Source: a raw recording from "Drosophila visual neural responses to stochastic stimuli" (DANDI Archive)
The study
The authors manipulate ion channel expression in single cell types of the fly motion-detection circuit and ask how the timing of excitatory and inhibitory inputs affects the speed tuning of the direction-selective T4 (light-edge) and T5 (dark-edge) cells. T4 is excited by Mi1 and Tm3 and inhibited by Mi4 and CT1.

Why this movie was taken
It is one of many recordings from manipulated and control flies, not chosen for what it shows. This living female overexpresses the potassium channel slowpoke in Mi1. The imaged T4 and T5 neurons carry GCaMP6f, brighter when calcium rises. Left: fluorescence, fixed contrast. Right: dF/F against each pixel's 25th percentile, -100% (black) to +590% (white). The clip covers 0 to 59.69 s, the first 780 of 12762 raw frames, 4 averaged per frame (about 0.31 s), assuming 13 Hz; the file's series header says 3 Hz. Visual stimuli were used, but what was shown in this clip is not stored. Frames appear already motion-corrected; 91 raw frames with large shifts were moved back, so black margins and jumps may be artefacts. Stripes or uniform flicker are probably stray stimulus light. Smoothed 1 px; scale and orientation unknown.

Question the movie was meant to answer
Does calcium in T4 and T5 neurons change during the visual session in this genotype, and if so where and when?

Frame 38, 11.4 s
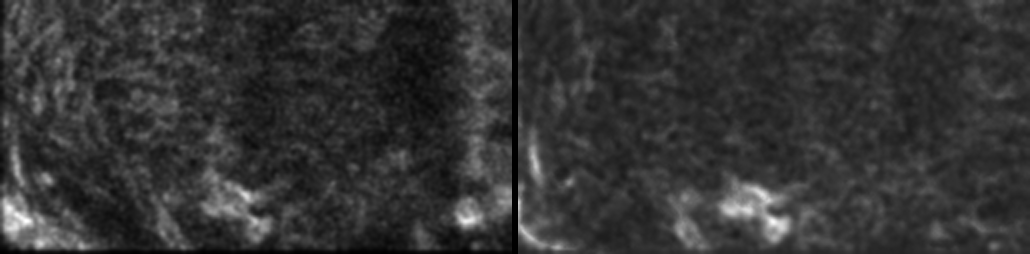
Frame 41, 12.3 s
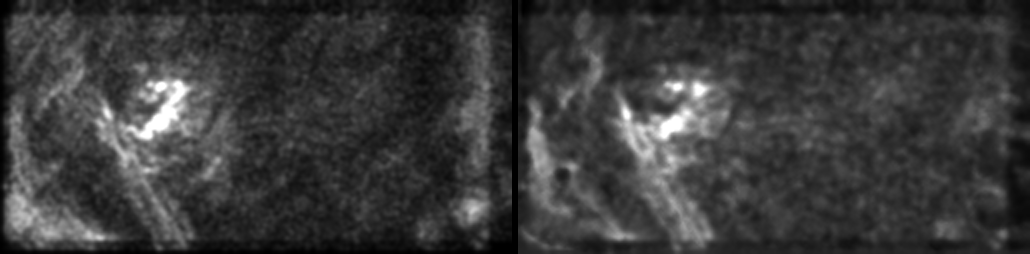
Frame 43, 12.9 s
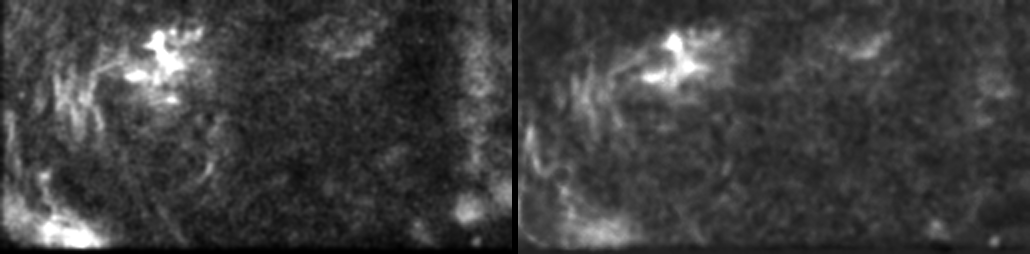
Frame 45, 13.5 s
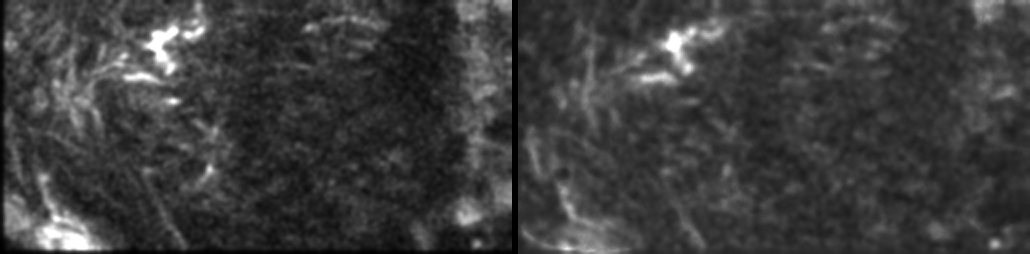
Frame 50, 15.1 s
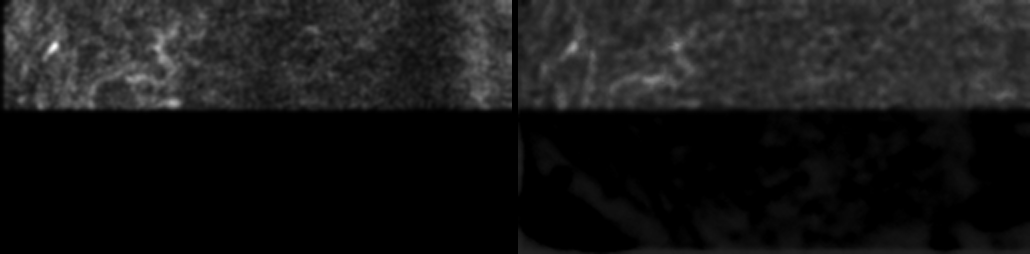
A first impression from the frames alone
Opposite sweeps seem to recruit two parallel, offset tracks of T4/T5 processes instead of retracing one track. Seen: at the same level along the sweep axis, the inward first and second episodes (11.4-12.3 s and 23.7-24.6 s) light processes close to the bundle. The returning third episode (33.8-34.8 s) lights processes farther from the bundle, by roughly a tenth of the field width by eye. The offset appears near the starting edge (star-shaped cluster versus paired spots) and again midway (ring and arch versus branched cluster). Bundle and strip seem to move much less. Early in the fourth episode (45.8 s) the main cluster also lies on the far track. Known: lobula plate layers separate T4/T5 axons by preferred direction, and neighbouring layers prefer opposite directions. Inference: the two tracks could be two such layers, so direction selectivity would be visible as anatomy in an unlabelled mix of cells. The notes describe the third wave as retracing the first backwards and miss this offset. Caveats: the fifth, inward episode lies between the tracks after the lasting depth change, and the third episode starts with groups on both sides.

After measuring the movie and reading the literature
Opposite sweeps light two neighbouring layers of motion cells
In five of six flies, activity sweeping one way lit one thin band of motion-detecting nerve endings and activity sweeping back lit a second band alongside it, as expected from the known layered direction map of the fly brain.

No stimulus log or layer label is available, so the stimulus and layer identities below are inferred.

T4 and T5 cells send their endings into the lobula plate, where endings preferring the same direction share a layer. The first reader noticed that waves travelling opposite ways lit displaced tracks and guessed these were two layers. The sight holds in the pixels, the guess is well supported, and the result is textbook.

In the main fly the third wave lies 18-34 px farther from the bundle than the first in 8 of 10 bands, about 11% of the field, while the second lies on average within 1 px of the first. In the top two bands one group answers both bright sweeps. Residual movement was at most 5 px, and resting texture before wave 3 matched the start at 0.95.

Tracks were chosen from waves 1 and 3 and tested on waves 2 and 4. The near-minus-far response was 1.32 and then -1.73, against -0.01 to 0.04 in ten quiet windows. Four of five other flies pass the same test, including the RNAi fly and both controls. One overexpression fly, dim and noisy, fails. A simpler count of winning bands proved too weak, because quiet windows sometimes score as high.

What separates the tracks is sweep direction. Stray light brightens at waves 1 and 3 and darkens at 2 and 4 in all six movies, so brightness polarity alternates while the track does not. Peak time reverses between waves 1-2 and 3-4 with the expected sign in all six, weakly in two. I infer a bright then a dark edge one way, then both back.

Could processing have made it? Four raw frames were averaged and 91 shifted back, leaving lost parts. Unregistered frames give the same band scores. With intact frames only, the bright-pair offset stays at 27-43 px, though wave 2 is left with three frames and 5 of 6 bands. Focus drifted after wave 3, so waves 4 and 5 of this fly are weaker evidence. The excerpt gives one sweep per direction and polarity, always in one order. Wave 5 returned to the near track in three of six flies and was indecisive in the others, this one included, so order effects are unlikely but not excluded.

The nearest paper opened maps direction-specific sublayers in T4 and T5 terminals labelled together. A review credits Maisak et al. 2013 with one direction per layer, and another study begins recordings with moving edges to sort terminals. The source paper could not be opened; its record takes direction selectivity as given. Nothing biological is left as new.

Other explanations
1. Movement, focus change or lost frame parts, about 2% for the main ON pair. For: 91 corrected raw frames; focus changed after episode 3. Against: 5 px shifts at most, texture 0.95 before episode 3, same band result unregistered, offset kept with intact frames only, and repeats in steadier movies. Episode 4 of main alone would not exclude it.

2. Tracks separate ON from OFF cells, under 1%. Against: episodes 1 and 2 share the near track and 3 and 4 the far track while the background steps alternate.

3. Order or adaptation, about 3%. For: the two directions came in the same order in all six movies; episode 5 does not clearly return to the near track in main, 15982386 (0.92 v 0.75) or 15983360 (0.28 v 0.33). Against: fresh far pixels barely answered in episodes 1-2 (0.7, 0.2), and episode 5 returned to near pixels in 3 of 6 movies (1.62 v 0.75, 2.44 v 0.51, 2.15 v 0.52). Episode 5's own direction is not established.

4. Effect of slowpoke in Mi1, about 1%. Against: also in the RNAi fly and both control flies.

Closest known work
NEAREST OPENED: PMC5047565. T4 and T5 terminals labelled together with GCaMP5; each cardinal direction activates specific lobula plate sublayers. Same: direction-specific bands in an unlabelled mix. Differs: gratings, focus on diagonals. Left as new here: nothing biological, only the same map recovered from a one-minute clip of edge-like sweeps.

PMC7069908 (review, opened): Maisak et al. 2013 found a different direction in each lobula plate layer, with T4 answering ON and T5 OFF edges. Maisak itself was not opened.

PMC13211874 (opened): selects T4/T5 terminals by responses to ON and OFF edges in four directions at the start of every recording, like the routine inferred here.

PMC5737883 (opened): upward-tuned subtype c labelled in layer 3. PMC5582866 (abstract only): four subtypes of both T4 and T5.

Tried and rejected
- Landmark registration to remove the offset: it stayed.
- Unregistered frames: same band scores, 6/6 and 6/6. Intact frames only: ON offset stays, but episode 2 keeps just 3 frames and 5/6 bands.
- Counting winning bands as proof: too weak, since quiet windows reach similar counts in some movies; replaced by the amplitude test against quiet windows.
- Whole-box OFF offsets: unstable, 5/8 bands in main and 36/48 over six movies, partly because bundle fibres enter the box in episode 4.
- Pixel direction index: mixed with ON/OFF amplitude, since 54-59% of pixels pass |index|>0.33 even for same-direction pairs in main. Not used as proof.
- Map correlation does not separate same from opposite directions in 15982386 (0.12 and 0.03 v 0.14 and 0.07).
- Naming the layer pair: not possible without orientation and stimulus axis.

